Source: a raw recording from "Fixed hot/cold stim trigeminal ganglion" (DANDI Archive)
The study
Larval zebrafish are imaged by two-photon microscopy while flowing water is warmed and cooled in a fixed sequence. Several planes are recorded per fish, each with its own run. The target is the trigeminal ganglion, which holds the head's somatosensory neurons.

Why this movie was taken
It is plane 0 of fish 53 (6 days old, nac -/-; Elavl3-H2B:GCaMP6s). The indicator is in neuronal nuclei and brightens as calcium rises. The file name says 'vglut', possibly a second label. Single grey panel, one optical plane; neighbouring brain and ganglia may be in view, and no structure is labelled. 198 frames, 0-1073 s, each averaging 13 raw frames (5.4 s), so brief events are blurred. Pixels 0.434 µm, field about 167 µm. Contrast fixed; motion and bleaching uncorrected; sideways or depth shifts can mimic activity. Approximate water temperature: 24.7 °C at 0 s, 19 at 78 s, 25 at 104 s, 31 at 163-173 s, 29 at 194 s, 34 at 225 s, 32 at 251-318 s, 19-18 at 414-498 s, 25 at 545-628 s, 32 at 662-729 s, 25.5 at 810 s, 24.5 at 868 s, 18.5 at 925-971 s, 29 at 1008-1023 s, 26 at 1053 s, 32 at 1073 s.

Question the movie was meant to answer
Do neurons in this plane change brightness with water temperature, and if so which ones and when?

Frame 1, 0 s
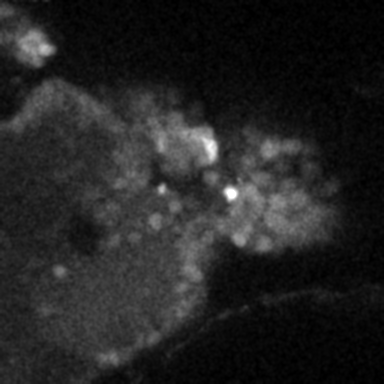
Sensory neurons of the trigeminal ganglion carry touch, chemical and temperature information from the larva's head. Each sends one branch into the skin and another into the hindbrain. In other work on larval zebrafish, heat excites part of this population, partly through TRP channels such as TRPV1; cooling can be signalled by cold-activated cells or by warm-driven cells falling silent. Firing lets calcium in, some of it reaches the nucleus, and H2B-GCaMP6s there brightens, with a lag and slow decay of seconds. The warming and cooling sequence therefore asks which neurons follow absolute temperature, which follow its change, and which ignore it.

At 0 s the fish sits in 24.7 °C water, before the first cooling. The packed, rounded nuclei in the lobe bulging away from the large tissue mass are probably ganglion neurons, and the mass itself, with a dim interior and scattered nuclei, is probably brain; the brighter clump between them could be another part of the ganglion or a neighbouring one. Most nuclei in the lobe show modest, uneven indicator signal, while one small spot at its brain-facing edge is far brighter. That cell may be active, but high expression, chronically raised calcium or a dying cell would look the same, so this frame is only the baseline.

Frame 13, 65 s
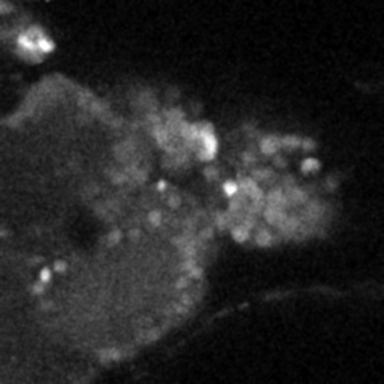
Before cooling has properly begun, many ganglion neurons fire together. At 27 s, in water still near 24 °C, H2B-GCaMP6s brightens in one 5.4 s frame across about a third of the main lobe mass, with the brightest nuclei more than doubling; most of it is gone by 33 s. A clump nucleus and a brain nucleus brighten with them. So little thermal change makes touch, flow or a movement by the fish likelier triggers. The tissue jerks by only about 0.5 µm, and the nuclei keep their places, so this is more than a shift of the plane.

A separate, sparse signal follows the cooling toward 19 °C. A neuron at the lobe's outer edge, dim until about 33 s, begins to rise at 44 s, near 22.5 °C, and is strong by 65 s; a fainter neighbour joins from about 60 s. Cold-gated channels or closing potassium leak channels could drive them, though one cooling step cannot exclude spontaneous firing. The separate cluster beyond the brain's edge rises just as early, from 38-49 s. In the brain, a second nucleus beside the one active at 27 s flares by 60-65 s. The bright spot at the brain-facing edge barely changes, favouring high expression or chronically raised calcium.

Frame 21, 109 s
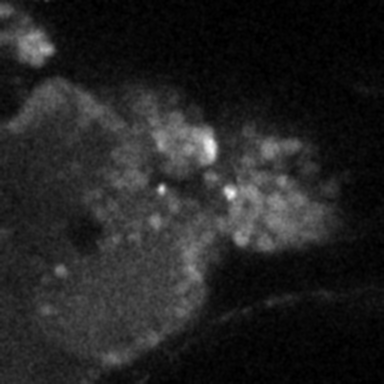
The outer-edge neuron's calcium falls as the water rewarms, which strengthens the case that it is driven by cold. H2B-GCaMP6s stays bright there through 71-82 s, around the 19 °C trough, then fades at 87-93 s and is nearly gone by 103-109 s, when the water is back near 25 °C. Near the trough the response widens: a neuron just inward, several along the lobe's margin and, faintly, nuclei in the outer part of the bright clump rise at 65-82 s and all fade by 93-103 s. They may have colder thresholds, or simply need longer cooling. Indicator decay lags firing, so most probably stopped early in rewarming, but this cannot separate a response to absolute cold from one to cooling.

The separate cluster dims with them, while the flaring brain cell fades from 82 s and is lost by 93 s, with one neighbour persisting. Most of the main mass changes little.

Two cells go the other way. A nucleus inside the bright clump becomes distinct from 93 s, and a small cell between clump and brain brightens from 98 s to 109 s. Either could be warming-driven, but the tissue drifts about 2 µm, so depth shift may contribute to these and to the losses at the outer edge.

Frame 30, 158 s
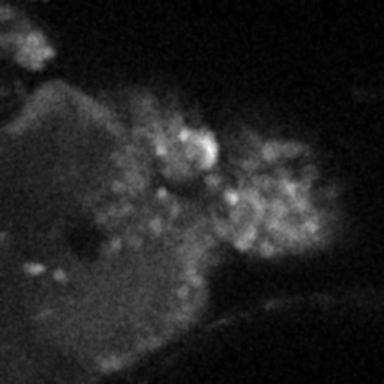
Many ganglion neurons again fire at once, this time as warming carries the water from 25 to 30 °C. The lobe stays near baseline through 153 s, then within one 5.4 s frame H2B-GCaMP6s brightens in scattered nuclei in its middle and toward its outer and lower edges. The pattern closely matches the burst at 27 s, when the water was only 24 °C, so the same neurons are being recruited and warmth is not their only trigger. Heat-sensitive TRP channels could excite some directly; equally, heat may make the fish move and the movement stimulate them. The outer-edge cold-responsive neuron stays dim.

The clump nucleus and the brain nucleus that joined the burst at 27 s brighten again here. That brain nucleus lies beside, but is distinct from, the one that flared in the cold, so the two carry different signals. The tissue jerks by about half a micrometre at this moment, which fits a movement. Because the same nuclei brightened earlier with the plane about 1-2 µm away, depth shift alone is unlikely. Whether the burst lasts through the warm period will help decide what drives it.

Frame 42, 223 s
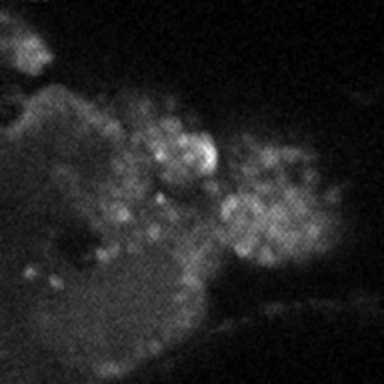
The ganglion burst peaks and dies while the water stays warm. H2B-GCaMP6s in the main-mass nuclei is highest at 163 s and has mostly faded by 169-180 s, although the water stays near 31 °C until at least 173 s; one mid-lobe neuron stands out at 169 s and is gone by 180 s. The same nuclei flash again, more weakly, at 207 s and 218-223 s as the water climbs from 31 to 34 °C. Repeated brief discharges suggest heat-provoked events, perhaps bouts of movement, more than a steady report of warmth.

Clump neurons follow other courses. One inside it rises by 191 s as the water slips toward 29 °C, is intense at 202-212 s during rewarming, and is lost by 223 s; slight cooling or spontaneous firing could drive it. A more brain-facing nucleus brightens from about 160 s and stays raised, as a warm-driven cell would. The small cell between clump and brain brightens again at 163-180 s, after this warming too, then fades.

The very bright cell at the lobe's brain-facing edge keeps dimming, perhaps through falling calcium or slow depth drift. At 223 s motion blurs the plane, but two brain nuclei brighten there while their neighbours do not, so activity is likelier than a shift.

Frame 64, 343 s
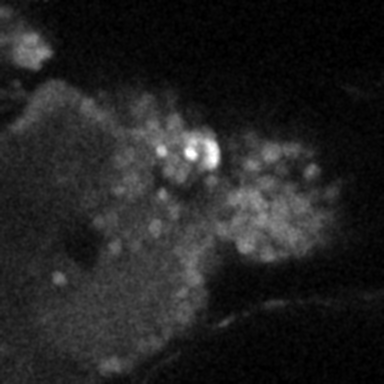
The ganglion's main mass still gives no sustained response while the water holds near 32 °C, but it is not silent. The nuclei that burst at 27 and 158 s flash briefly at 240, 278 and 305 s, each time back to baseline within a frame or two. Intermittent discharge in constant heat argues against sensitivity to warming rate and fits neurons or movements provoked by heat. Two brain nuclei seen at 223 s brighten again at 240 s, having faded between, and one repeats at 278 and 305 s, so this looks like firing in step with the ganglion more than motion.

One nucleus on the brain-facing side of the bright clump does stay bright throughout, making it the best candidate here for a steady warmth signal.

The neuron inside the clump fires in bouts instead. Its signal returns by 261 s, strengthens at 283 s, wanes by 321 s and is intense at 343 s, probably as the water starts cooling. The bout's growth and decline at a steady temperature fit spontaneous bursting, though cooling from warmth may contribute.

A nucleus at the lobe's outer edge is modestly brighter at 343 s; it could be an early cooling response. The bright cell on the brain-facing edge continues to fade.

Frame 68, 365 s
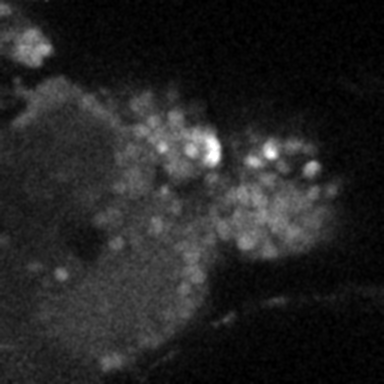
A small group of ganglion neurons raises its calcium as the water cools from 32 °C, renewing the evidence for a sparse cooling signal. Two neighbouring nuclei along the lobe's edge nearest the bright clump brighten at 354 s and are strong by 359-365 s; the outer-edge nucleus that was modestly bright at 343 s, probably the earlier cold-responsive cell, climbs clearly from 359 s. The main mass of lobe nuclei barely changes. The tissue moves about 2 µm, but the three rises persist across frames, so depth shift alone is unlikely.

If cooling is roughly steady, the water is still in the mid-to-upper 20s, warmer than or close to the 24.7 °C at which the outer-edge cell was dim. That would favour neurons detecting falling temperature over a fixed cold threshold.

The neuron in the bright clump instead fades from 354 s, so sustained cooling does not keep it firing; spontaneous bouts or a brief response to cooling onset remain possible.

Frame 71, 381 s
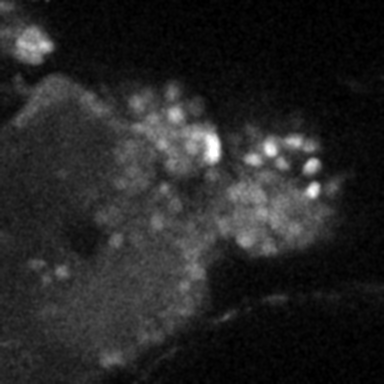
Cooling is now recruiting further ganglion neurons in sequence, so the cold signal grows by adding cells as well as by stronger responses in each. The two early responders near the bright clump hold their H2B-GCaMP6s signal, and the outer-edge neuron keeps climbing. A neuron just beside it, dim at 365 s, rises at 370 s and is among the brightest in the lobe by 381 s. Three fainter nuclei in the same marginal band brighten more gradually, mainly at 376-381 s.

The water falls from about 25 to 23 °C in these 16 s. Staggered onsets could reflect different cold thresholds, perhaps from different mixes of cold-gated and potassium leak channels, or different skin depths. The responders gather along one margin while the main mass stays flat, suggesting a spatially grouped subtype.

The same recruitment reaches the outer part of the bright clump, where nuclei that rose faintly in the first cooling start upward from 365-370 s, and the separate cluster brightens too. The clump's brain-facing nucleus, bright through the warm hold, moves the other way and fades, as a warm-driven cell should. Two faint brain nuclei reappear beside the persistent one; drift of about 1 µm makes these least secure.

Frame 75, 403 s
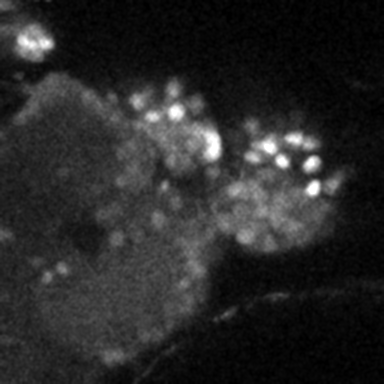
The ganglion's cold response is now changing membership as the water nears its 19 °C trough, with some neurons still being recruited while an early one declines. A neuron just inward of the two early responders climbs steadily from 387 s to become one of the brightest at 403 s, and a faint nucleus beyond the outer-edge pair also strengthens. One early responder peaks at about 392 s and is weaker by 403 s, although cooling continues. It may adapt, or prefer milder cooling, while its neighbour and the outer-edge pair stay strongly active. The main lobe mass remains largely flat.

Recruitment is equally strong in the bright clump: at least five nuclei in its outer part pass half their final rise at 381-392 s, the same moment as most margin cells. This makes it likely that clump and margin carry one shared cold signal, perhaps as parts of one ganglion or as neighbouring ganglia with similar receptors. The separate cluster also reaches half its rise by about 387-392 s and keeps intensifying, so it responds within the margin's sequence and not after it. In the brain, the nucleus that flared in the first cooling strengthens again, while a neighbour fades; drift of about 1 µm could contribute.

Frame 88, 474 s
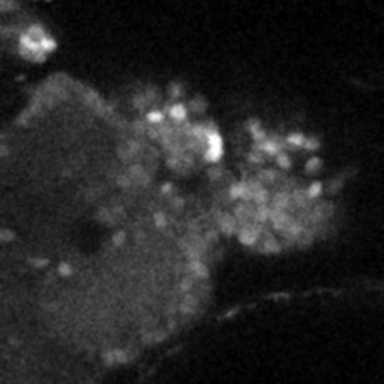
Most cold-recruited ganglion neurons are adapting: their calcium falls although the water stays at 19-18 °C. The neuron just inward of the early responders keeps strong H2B-GCaMP6s signal through 425 s, then declines from 436 s. In the outer-edge pair, one cell is much weaker by 452-474 s while its partner holds longer and is still visible at 474 s; the faint nucleus beyond them nearly disappears by 452 s. Two neighbours farther along the margin fade least. A decline over tens of seconds is slower than indicator decay alone, so firing probably wanes gradually through channel inactivation or potassium currents, leaving a smaller sustained signal in some cells. This favours sensitivity to cooling, with a variable steady-cold component.

In the bright clump, one nucleus fades by 452 s while two stay bright, so its neurons also differ in persistence. The separate cluster remains active. The main lobe mass and the clump's brightest edge stay steady, arguing against bleaching, although slight depth drift may affect the margin and the brain nucleus lost by 452 s.

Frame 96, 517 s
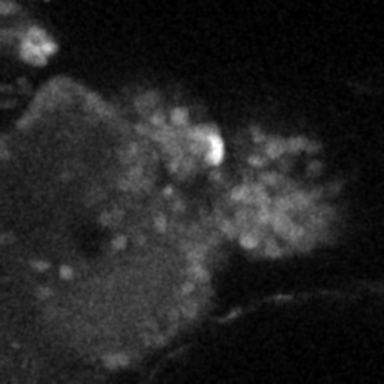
Rewarming probably silences the cold-driven ganglion neurons that had kept firing. The band along the lobe's margin holds its H2B-GCaMP6s signal through 501 s, while the water is near 18 °C, then weakens at 512 s and is close to background by 517 s, as the water starts toward 25 °C. Recruitment was staggered over tens of seconds, but this loss is nearly synchronous, so warming probably closes the remaining cold-sensitive drive in all of them. This strengthens the case for a steady-cold component beneath the adapting response. The outer-edge neuron wanes earlier, from 479 s, and is lost by 512-517 s.

One neuron at the margin's end nearest the bright clump flares at 490-501 s in stable cold and fades by 512 s, suggesting a late burst or spontaneous firing.

In the clump, one bright nucleus fades by 490-496 s and its partner dims mainly at 512-517 s; the separate cluster also dims. A shift of about 2 µm at 517 s exaggerates some losses and probably explains a newly visible brain nucleus, but the decline was already under way at 512 s.

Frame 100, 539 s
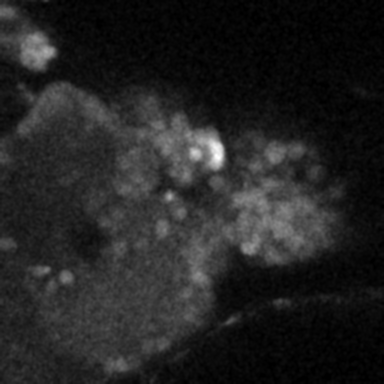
One neuron in the bright clump switches on as the water rewarms toward 25 °C, just as the remaining cold-driven activity ends. Its nucleus, just inside the clump's brightest edge, is indistinct at 517 s, emerges at 523 s and strengthens through 534-539 s, a steady rise unlike a single-frame motion jump. It lies where a nucleus also became distinct late in the first rewarming and fired in bouts in warm water, and it was silent through the whole cold hold, so this is very probably the same cell. It may signal warming from cold, rebound after cold inhibition, or simply burst whenever the water is not cold.

In the lobe, the margin neurons are back at their pre-cooling level by 523-534 s; two neighbours still distinct at 539 s show no more than the baseline signal they had before cooling. The near-synchronous loss at 517 s therefore marks real silencing by rewarming. The main mass shows no burst like that at 158 s, so rewarming within this cool range does not engage those cells. The separate cluster dims slightly; a drift of about 2 µm could explain that and the changing brain nuclei.

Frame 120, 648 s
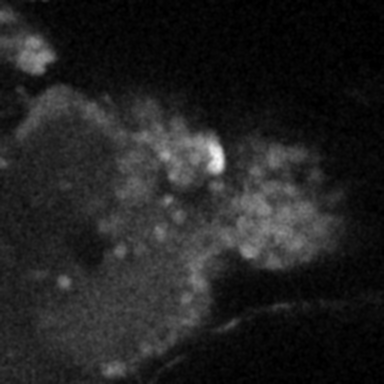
Ganglion activity settles while the water holds near 25 °C, but two neurons still fire in bouts, probably without thermal drive. The neuron inside the bright clump loses its H2B-GCaMP6s signal by 556 s, is bright again at 577 s, and fades through 594-610 s. Firing again at steady temperature weakens my 539 s suggestion that it signals rewarming and favours spontaneous bursts. A neuron at the lobe margin's clump-facing end also flares at 577 s and is lost by 594 s. It lies about 11 µm from the cell that flared in stable cold at 490-501 s, so these are two different neurons, and occasional isolated firing is not peculiar to one of them.

The clump's brain-facing nucleus, bright through the earlier warm hold, is dim here at 25 °C although the tissue is back in almost the same place along the direction it drifts with temperature, which strengthens its claim to follow warmth.

The two persistent neighbours along the margin remain faintly visible, so part of their signal is probably baseline expression. By 648 s renewed warming has brought the water to about 29.5 °C, yet the main lobe mass stays flat, without a burst like that at 158 s. A heat threshold near 30 °C may not have been reached.

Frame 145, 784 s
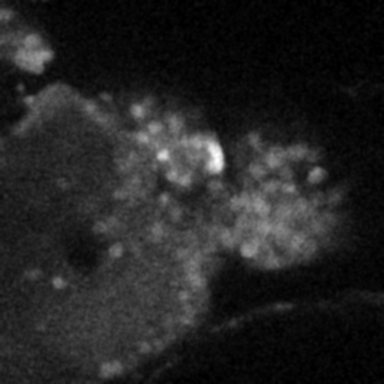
As the water passes 30 °C the ganglion's main-mass neurons discharge together again. The nuclei that burst at 27 and 158 s flash at 654, 675, 697, 719 and 746 s, mostly about 22 s apart and each lasting roughly one frame, then stop as cooling proceeds. None is as large as at 158-163 s. Repeated brief discharges in steady heat fit a heat-provoked event, such as struggling, more than a continuous thermal report.

The outer-edge neuron then raises its calcium in its third response to cooling. Its H2B-GCaMP6s is dim through the warm hold, faintly visible at 741 s, distinct at 763 s and strong by 784 s. The water is then near 28 °C, the temperature at which this cell was dim during warming at about 643 s. That is good evidence that it detects falling temperature over a fixed cold threshold. A faint nucleus at the margin's clump-facing end joins by 784 s, so recruitment may again be staggered.

The clump's brain-facing nucleus brightens from 654 s and stays bright through 784 s, its second long rise in warm water, so it probably reports sustained warmth with a lag. Lower nuclei fire in bouts from about 719 s, and outer clump nuclei, which responded to cold before, strengthen by 784 s.

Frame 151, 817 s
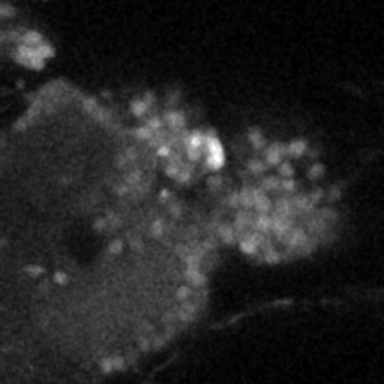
The ganglion again recruits margin neurons in sequence, and some begin to quiet as cooling slows. A neuron along the lobe's margin, between the outer-edge cell and the clump-facing end, gains H2B-GCaMP6s signal from 790-795 s and is strong by 801 s, and the cell beside the outer-edge neuron flares at 795-801 s. That second cell is nearly lost by 817 s, and the outer-edge neuron dims from about 806-812 s. Cooling averages near 0.10 °C/s from 759 s to 810 s, then about 0.02 °C/s to 868 s. A decline while the water is still cool fits sensitivity to cooling rate, although adaptation would look similar.

A marginal nucleus toward the clump and one just inward stay distinct at 817 s, so persistence again differs among cells. The main mass stays flat.

Just inside the clump's brightest edge, a nucleus brightens at 801 s, weakens, then stands out at 817 s. It lies about 5 µm from the intermittent burster, so it is probably a neighbouring neuron, newly active as the water reaches about 26 °C. A drift of about 2 µm may contribute here and to the brain nucleus that sharpens.

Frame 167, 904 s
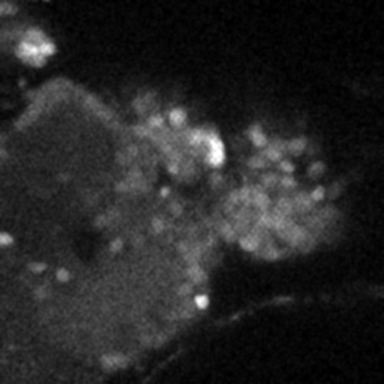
Ganglion margin neurons keep firing while the water barely cools, from 25.5 to 24.5 °C, which weakens my claim that they mainly follow cooling rate. A marginal neuron holds strong H2B-GCaMP6s signal at 833-861 s, then fades; one at the outer edge peaks at 861-877 s and is dim by 904 s, although cooling has resumed. These bouts may be slow steady-cool firing or spontaneous. Another outer-edge cell is bright at 833-844 s, wanes, and returns at 904 s, when nuclei at the clump-facing end also strengthen, probably new cold recruitment. The main mass stays flat.

The separate cluster is half-way up by 904 s, near 21 °C and in step with those margin cells, its third response to cooling. In the clump, the nucleus that appeared at 801-817 s is lost by 877 s as an outer, cold-responsive one rises from 888 s.

A cell at the brain's edge becomes intensely bright between 822 and 828 s, without any tissue shift, holds for about 75 s, then dims from 904 s in the same place. Onset at near-steady temperature suggests a non-thermal calcium surge, perhaps prolonged firing or cell injury; a cell drifting into the plane would be unlikely to appear so abruptly.

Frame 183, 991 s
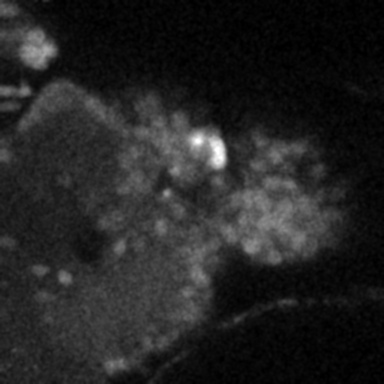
Renewed cooling again drives the ganglion's margin neurons, and stable cold separates adapting from persistent cells. H2B-GCaMP6s intensifies by 920 s in neurons at the clump-facing end, along the margin and at the outer edge. At about 18.5 °C, this outer-edge cell wanes from 948 s, while the other two stay active through 975 s. Another marginal cell joins at 948-964 s, and one between lobe and clump appears at 975 s. The outer-edge neuron that led the earlier coolings barely rises this time, perhaps still adapted from its firing at 763-877 s. This supports mixed cooling and steady-cold sensitivity with a memory of recent activity.

By 991 s these signals are nearly lost as the water rewarms, and the separate cluster dims. Motion and a probable depth shift exaggerate this, though the main mass remains recognisable and shows no warming burst.

In the clump, outer nuclei fade during stable cold, as the margin's adapting cells do, while the nucleus inside its brightest edge that was active from 801 s rises again from 948-964 s. It is not the earlier burster, which stays silent in this cold, so the two neighbours fire under different conditions.

The brain-edge cell's surge fades in place to near baseline by 920 s, over a few frames as indicator decay would give, making lasting calcium overload less likely.

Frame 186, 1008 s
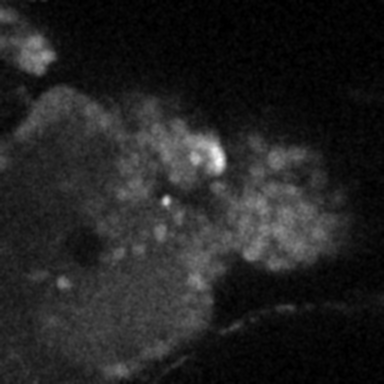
The main ganglion mass gives no warming burst, although the water climbs from about 18.5 °C at 971 s to nearly 29 °C at 1008 s, on average at least as fast as the approach to the 158 s event. Its H2B-GCaMP6s level stays nearly flat. Since its brief bursts also occurred in steady heat near 32 °C, warming rate alone is a poor explanation; a heat threshold near 30 °C fits better, apart from the early burst at 24 °C. Margin cold responders stay quiet, apart from one nucleus that becomes slightly more distinct by 1008 s.

In the clump, the nucleus bright at 991 s fades through 997-1002 s and is lost by 1008 s, while its neighbour just inside the brightest edge, the earlier burster, emerges by 1002 s after its silence in the cold. Its third appearance during rewarming from cold supports release from cold inhibition, although its bouts at steady temperature show that warming is not required. A small cell between clump and brain brightens at 997 s and strongly by 1008 s, as it did at 98-114 s and 163-180 s after earlier rapid warmings, which makes it a candidate for a transient warming signal.

A drift of 2-3 µm and probable depth change leave these single-cell changes insecure.

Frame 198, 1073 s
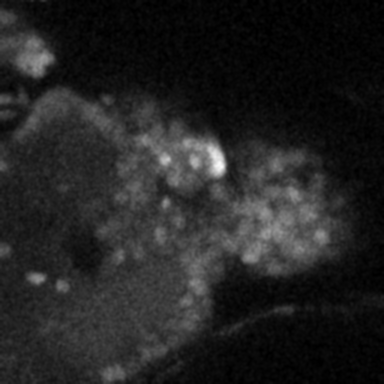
Rapid warming to about 32 °C again sets off a burst in the ganglion's main mass. H2B-GCaMP6s is nearly flat through 1062 s; by 1073 s several nuclei in the middle of the lobe and one near its outer edge stand out. They are largely the nuclei that burst at 27, 158-163 and 654-746 s, and a brain nucleus that joined the first two bursts brightens with them. With silence up to 29 °C, this fits discharges that become likely above about 30 °C. Tissue newly visible near the separate cluster signals movement at 1073 s, which could be cause or consequence, and the recording ends before persistence can be tested.

The margin neurons give no clear response to the dip from 29 to 26 °C, although a similar fall recruited the outer-edge neuron at 763-784 s. They may still be adapted from the cold that ended at 971 s, or the dip may be too short.

In the clump, the nucleus inside its brightest edge fades by 1029-1051 s and is visible again at 1062 and 1073 s, joined by the brain-facing one that stayed bright in the earlier warm holds. The small cell between clump and brain fades gradually from 1019 s, so its rise was transient.

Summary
Trigeminal sensory neurons convert skin temperature into firing. Calcium then enters their nuclei, where H2B-GCaMP6s brightens and decays over seconds. In the probable ganglion lobe, a sparse group along one margin responded to cooling. The outer-edge neuron rose at 44-82 s and faded on rewarming. From 343 s a larger set joined in sequence, together with at least five nuclei in the outer part of the neighbouring clump and the separate cluster; some declined by about 436 s in stable cold, others persisted to about 501 s, and rewarming silenced them by 517-534 s. They rose again from about 741 s and 904 s. In mammals, low-threshold cold fibres adapt while high-threshold ones fire late and long (PMC7025288); a similar mixture would fit, although firing at 833-877 s in barely cooling water complicates a pure rate signal.

The main mass was mostly flat but discharged together in brief bursts: once at 27 s near 24 °C, and otherwise only at or above about 30 °C (158-163, 218, 278, 305, 654-746 and 1073 s).

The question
Yes for cooling. Margin and outer clump neurons repeat their responses (54-82, 354-501, 784-801 and 904-975 s; compare 343 with 474 s). The tissue shifts over about 8 µm, largely in step with temperature (correlation 0.82), so drift had to be excluded: at matched positions along that drift, several margin, clump and cluster cells are far brighter in cold (925-970 s) than at 24-30 °C (125-153 s) while the main mass is not. The outer-edge cell began rising near 22.5 °C from a 24.7 °C start but near 27 and 30 °C from 32 °C, so it follows a fall from recent temperature more than a fixed threshold. Exact identity between coolings remains probable, and that cell barely answered the last one.

For warmth, the clearest candidate is one brain-facing clump nucleus, raised through both 32 °C holds and lowest in cold, including at matched drift position. It lagged, and was dim at 29 °C near 1008-1030 s. A small cell between clump and brain brightened after three rapid warmings (98-114, 163-180 and 997-1019 s). The main-mass bursts are real and heat-associated, but the strong one at 24 °C shows that heat is not required, and about half coincide with small tissue jerks.

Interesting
1. Main-mass neurons burst as one group, with a clump nucleus and sometimes brain nuclei, at times about every 22 s in steady heat. Heat may drive struggling, whose touch or motor signals excite them, or drive nociceptors directly. A patch of ganglion nuclei in another larva given a similar sequence also flashed together near 32 and 30 °C. Confidence in the grouping is high, in its cause low. Tail recording, paralysis and touch stimuli would separate these.

2. Cold-responsive neurons gather along one lobe margin and the facing outer part of the clump, and the separate cluster responds within the same sequence. They could share a subtype, birth date or skin territory, or belong to several sensory ganglia. A brain nucleus beside a persistent one also brightened in all three deep coolings, perhaps as a relay. Confidence in the repeated timing is high, in anatomy low. Anatomical markers, labelled cold channels and single-axon tracing would test it.

3. Two clump neurons about 5 µm apart behave differently: one bursts in cool-to-warm water and falls silent in both long cold holds, the other is active mainly from 801 to 991 s, including in cold. Bursting at steady temperature near 577 s suggests intrinsic activity suppressed by cold. A brain-edge cell also surges abruptly at 828-899 s without a tissue shift, from injury or prolonged firing. Confidence in the two identities is moderate. Constant-temperature volumetric recordings with behaviour monitoring would test this.

